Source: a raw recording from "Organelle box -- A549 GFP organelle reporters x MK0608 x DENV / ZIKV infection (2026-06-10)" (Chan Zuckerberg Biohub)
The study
Live human lung adenocarcinoma A549 cells carrying a GFP organelle marker and an mCherry virus reporter are filmed with or without dengue or Zika virus, and with the replication inhibitor MK-0608 or its solvent DMSO. It is one of many fields, not chosen for what it shows; fields of one well may overlap and are not independent replicates.

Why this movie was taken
It is the dengue virus plus DMSO (vehicle) arm, well C1. Top left: GFP-SEC61B, marking endoplasmic reticulum (maximum projection, perhaps not the cells' whole depth). Top right: label-free phase, one plane. Bottom left: mCherry pAL40, a dengue infection sensor; from general knowledge, not the record, such sensors are anchored in the endoplasmic reticulum and move to the nucleus when cut by viral protease. Bottom right: merge, GFP green, mCherry magenta. Spinning-disk confocal, 0.352 µm per pixel, four frames at 0, 6, 12 and 18 h after the first. Filming began a few hours after virus addition; exact delay and dose are not given. Fluorescence has fixed contrast, gamma 0.7, and may saturate; bleaching, drift and focus are uncorrected. Cells can move, divide or detach unseen between frames.

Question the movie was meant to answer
Do the distribution and brightness of the sensor and of the SEC61B marker, or the cells' appearance, change over 18 h, and in which cells?

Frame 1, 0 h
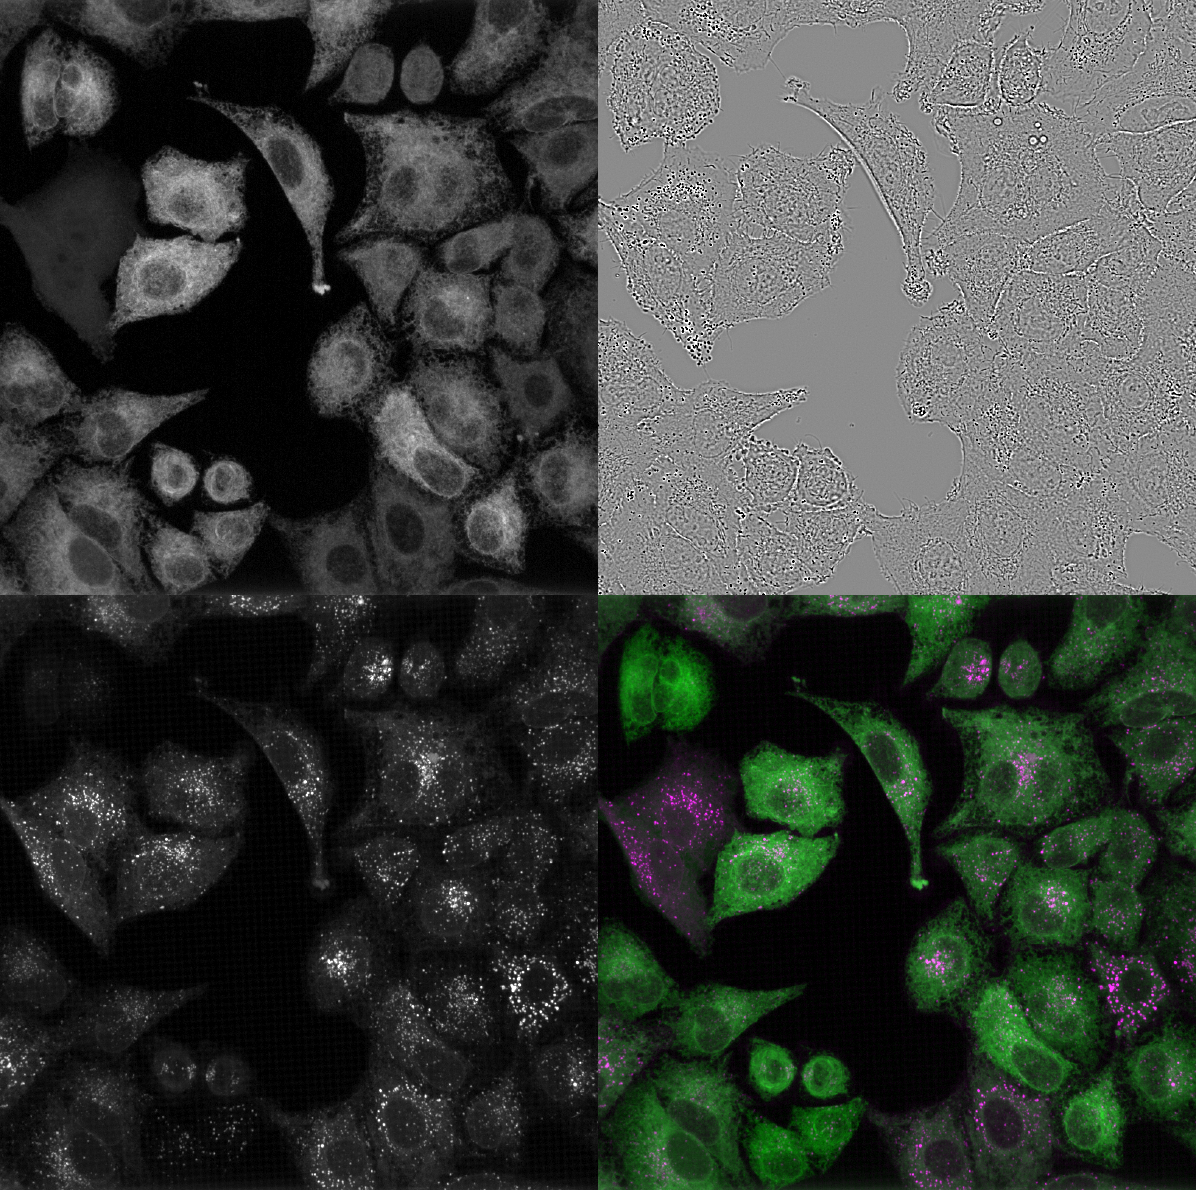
These A549 lung adenocarcinoma cells carry two reporters that start out associated with the organelle dengue uses. SEC61B, a translocon subunit, marks the endoplasmic reticulum, where the viral polyprotein is made, cut by NS2B-NS3 protease and assembled into replication sites on remodelled membrane. A related dengue sensor is ER-anchored and releases its fluorescent part to the nucleus once cut (PMC9640912), so nuclear mCherry would report protease activity. DMSO leaves replication uninhibited.

At this point the ER looks ordinary: SEC61B forms a lacy network reaching the cell edges, denser around the nucleus, with rims along the nuclear envelope. The sensor shows two pools. A faint cytoplasmic haze with rims around some nuclei is probably the uncut, ER-anchored pool, the substrate for the protease. Brighter puncta, often clustered beside the nucleus, are probably lysosomes or aggregates, since mCherry fluorescence persists in lysosomes; uninfected cells carry the same puncta, so they are not evidence of infection. No nucleus is clearly filled. The cells are therefore uninfected or too early for detectable cleavage.

Expression varies between cells: spread cells at the left have sensor but little SEC61B, whereas the bright rounded pair above them has strong SEC61B and almost no sensor, so it could hardly report infection. Small paired cells are probably recent daughters. Phase shows a spread, attached population with open gaps to move into.

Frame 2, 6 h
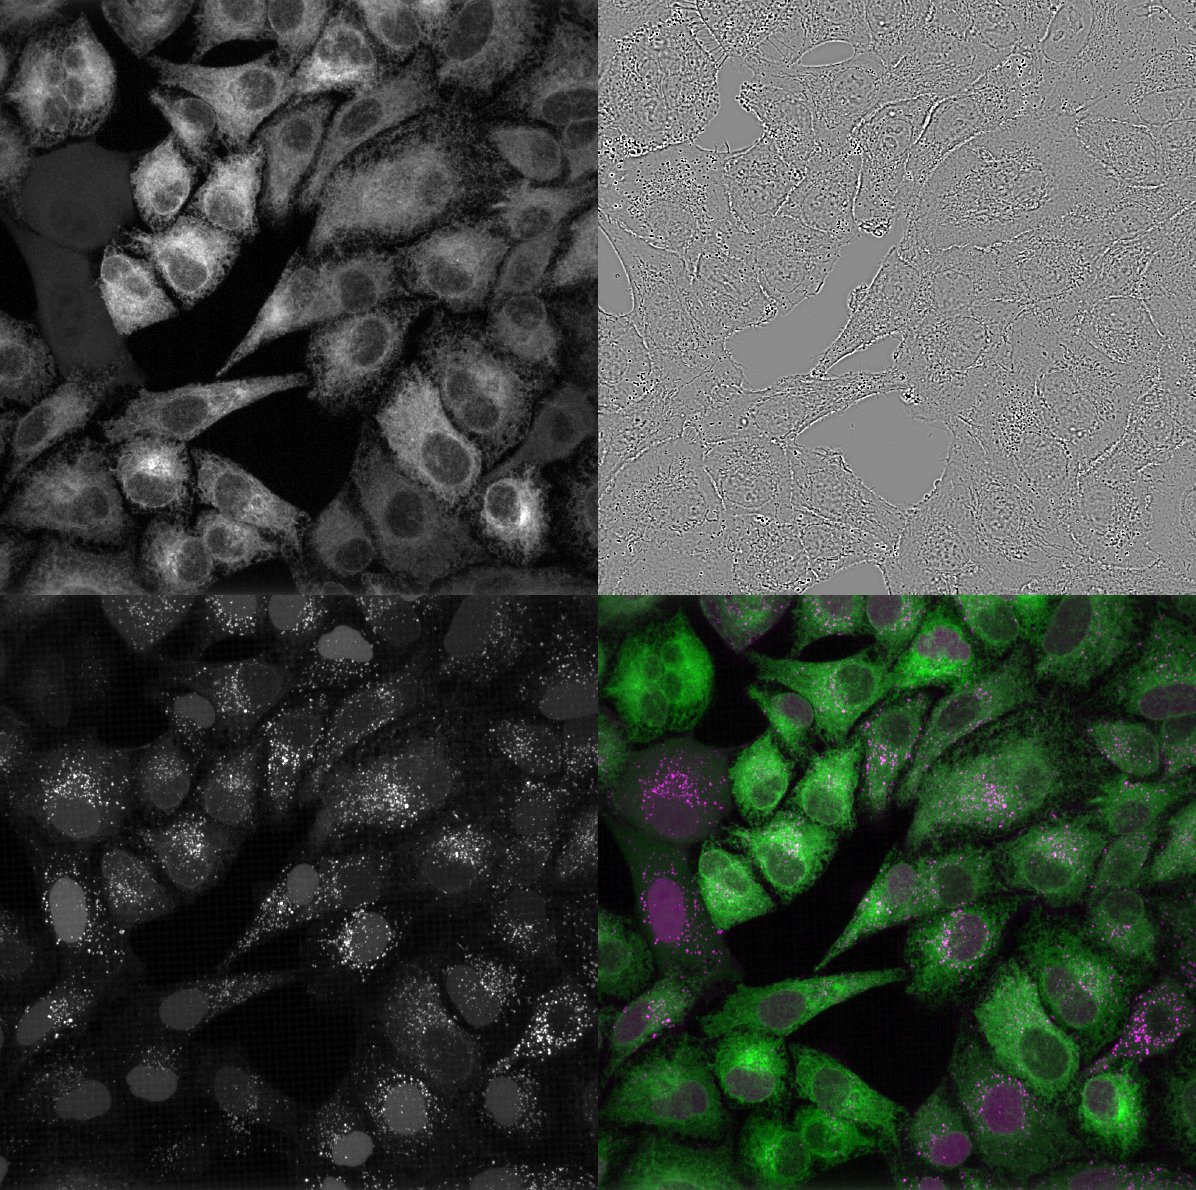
Viral protease has probably become active in a subset of cells. mCherry now fills nuclei that lacked it at 0 h, most strongly in the lower of two adjoining SEC61B-poor cells at the left, in one cell near the top and in several along the bottom. This fits cleavage at the ER freeing a fragment that is imported into the nucleus; uninfected fields filmed the same way show no comparable filling, so simple sensor leakage is unlikely. Other nuclei are faint or dark, including that of the right-hand cell with the brightest puncta, so infection is probably unsynchronised or incomplete. The sensor's cytoplasmic haze remains in many cells, so much of the substrate is still uncut. Puncta persist beside filled nuclei, supporting a separate pool.

Some nuclear-positive cells also concentrate SEC61B beside the nucleus, possibly early ER remodelling, though uninfected cells can carry similar moderate crescents. Most ER remains reticular.

The cells remain attached and spread into the gap. Two SEC61B-bright cells have apparently become four, consistent with division. The upper-left pair is still two cells, separated by a seam and each with a lobed nucleus or two nuclei; the left one has slightly more sensor in its nucleus.

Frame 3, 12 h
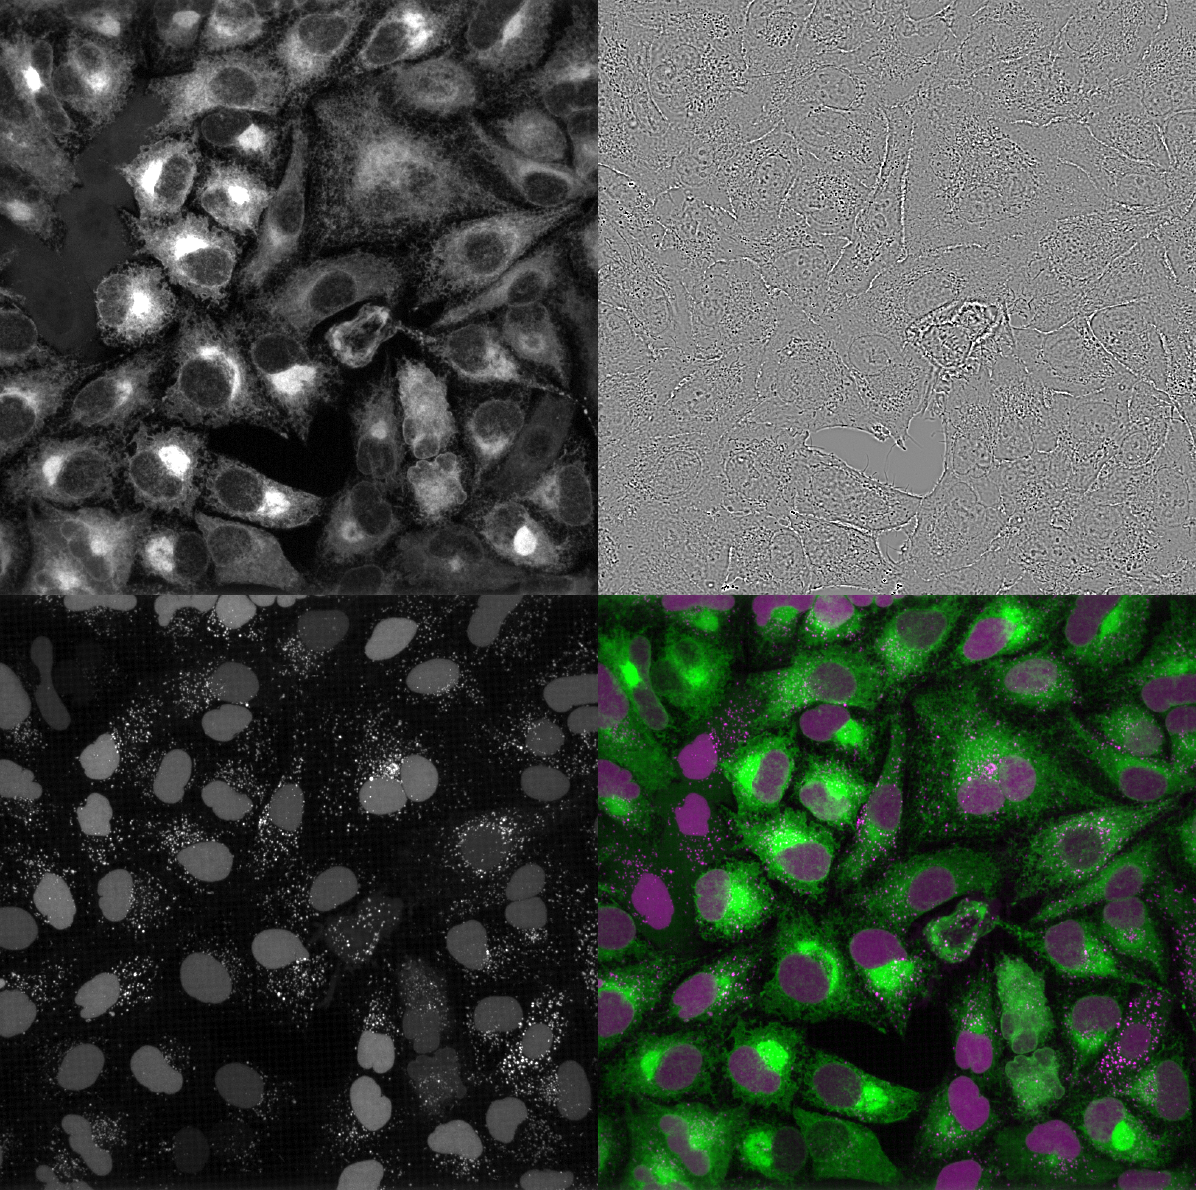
Viral protease activity is now detectable in most of the population, and replication is probably reorganising the ER. Nearly every nucleus is filled with mCherry, including many that were dark at 6 h, as expected if NS2B-NS3 keeps cutting sensor and the freed fragment accumulates. In step, the sensor's cytoplasmic haze has fallen to less than half its 6 h level, so the uncut, ER-anchored pool is being used up; uninfected cells keep theirs.

Over the same 6 h, SEC61B has condensed into dense masses beside many nuclei, some of them indented where they meet the mass. Uninfected fields and an MK-0608-treated infected field show little of this at 12 h, which strengthens the link to infection and replication. In live ER imaging of Zika, ER clusters converge into such perinuclear replication compartments, and dengue also uses them (PMC10754076), but SEC61B alone cannot identify them.

The two responses are only partly coupled. Several sensor-filled cells keep a reticular ER, suggesting that cleavage is detected first, whereas a cell near the bottom and the upper-left pair have masses beside faint nuclei, perhaps because they make little sensor.

Most cells stay attached and have nearly closed the gap. One central cell has retracted, trailing fibres, with sensor throughout and no nuclear outline; it may be in mitosis, though dying is not excluded. Two lower-right cells with lobed nuclei and diffuse cytoplasmic sensor may be recent daughters.

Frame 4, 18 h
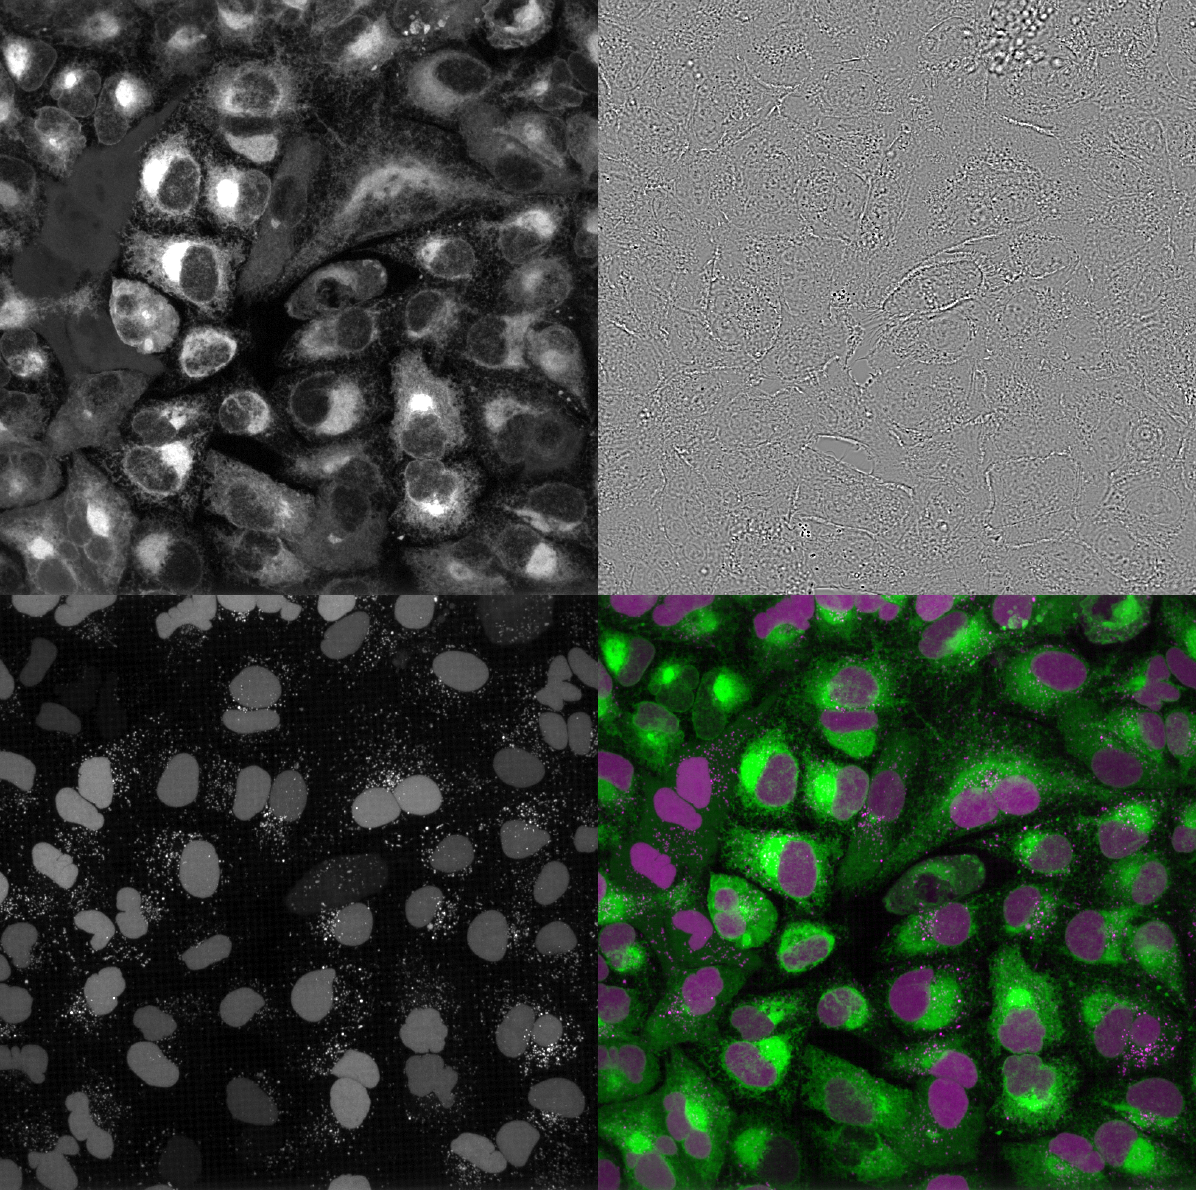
Sensor cleavage is slowing in the infected population, probably because little uncut sensor remains, while ER masses appear in further cells. Nuclei stay filled, with mCherry typically about a fifth brighter than at 12 h, a smaller gain than over the previous 6 h; the brightest nuclei, in the SEC61B-poor cells at the left and the large binucleate cell, gained clearly. The cytoplasmic haze has fallen further, fitting exhaustion of the ER-anchored substrate.

The lower-right pair with diffuse sensor at 12 h now has it in lobed nuclei, beside new SEC61B masses. That fits re-import after division followed by ER remodelling, though new cleavage is possible. The large binucleate cell has narrowed and gathered its ER around its nuclei. The two upper-left cells have apparently become four: two with modest nuclear sensor and two nearly without, all with SEC61B gathered beside the nucleus and most with a compact mass, so the ER response does not track sensor level. Some of the rise in mass number may thus come from division, since the densest SEC61B area hardly grew. One left-centre cell instead has diffuse ER and a lobed nucleus, perhaps after division.

Cells are more crowded, probably through division and inward movement. A central cell and one at the top have sensor throughout and no nuclear outline, as expected once the envelope opens in mitosis. A refractile, blebbed cluster at the top suggests death, but such clusters also occur in an uninfected field, and most cells remain attached.

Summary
In these A549 cells, dengue translates and replicates at the ER. The sensor probably reports viral protease by releasing mCherry to the nucleus, while SEC61B shows how the ER is arranged. At 0 h the ER was a lacy network, and the sensor lay in a faint haze, probably its ER-anchored pool, and in bright puncta, with no clearly filled nuclei. By 6 h a subset of nuclei had filled, and a few cells had gathered ER beside the nucleus. By 12 h most nuclei were filled, the haze had fallen to about a third of its starting level, and dense SEC61B masses had formed in many cells. By 18 h nuclear sensor had risen only about a fifth further, probably because substrate was running out, while ER masses had appeared in further cells. This order fits cleavage becoming detectable before large-scale ER reorganisation, probably as viral proteins build up. The cells mostly stayed attached, closed their gaps and became more crowded, probably through division and migration. Probable mitoses appear even among infected cells, and clear death was limited to a blebbed cluster at 18 h.

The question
Yes, both markers change. The sensor moves from cytoplasm to nucleus in a subset of cells at 6 h and in most by 12 h, with a smaller gain by 18 h. SEC61B condenses beside many nuclei, mainly between 6 and 12 h, though some cells keep a reticular ER and a few nuclei stay sensor-poor. Phase shows crowding and little clear death; uninfected fields crowd too. Comparison fields help with meaning. A second field of this well repeats both changes. Uninfected fields keep the haze and show neither nuclear filling nor masses of this kind, so both changes go with infection. In one infected field with MK-0608, nuclear filling was delayed rather than abolished and SEC61B masses were few by 18 h, so large-scale ER condensation probably needs active replication. These are few fields and single wells. Six-hour gaps, saturation and projection also limit cell tracking and brightness comparisons.

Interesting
1. Some cells have ER masses beside sensor-poor nuclei, near the bottom at 12 h and at the upper left at 12 and 18 h. They are probably infected but make little sensor, since such masses are rare without infection; SEC61B overexpression or stress remains possible in single cells. The mismatch is clear, its cause uncertain. Staining for NS3 and double-stranded RNA would test this.

2. Many nuclei at 12 and 18 h are lobed, indented or closely paired. ER masses may deform them, or division may be faulty, but sensor filling also makes their shape easier to see, and lobed nuclei occur at 0 h and in uninfected fields. My confidence that infection adds to this is low. Imaging every 10 minutes with a DNA and lamina marker, with uninfected controls, would separate these.

3. The two cytoplasmic sensor pools behave differently. The haze is lost as nuclei fill, only with infection, as expected of cut substrate. The puncta persist and dim only slightly, as they do in uninfected fields, so bleaching or focus is enough to explain that. My confidence is moderate. Lysosome staining and photoconvertible sensor would test whether the puncta are old, protected sensor.

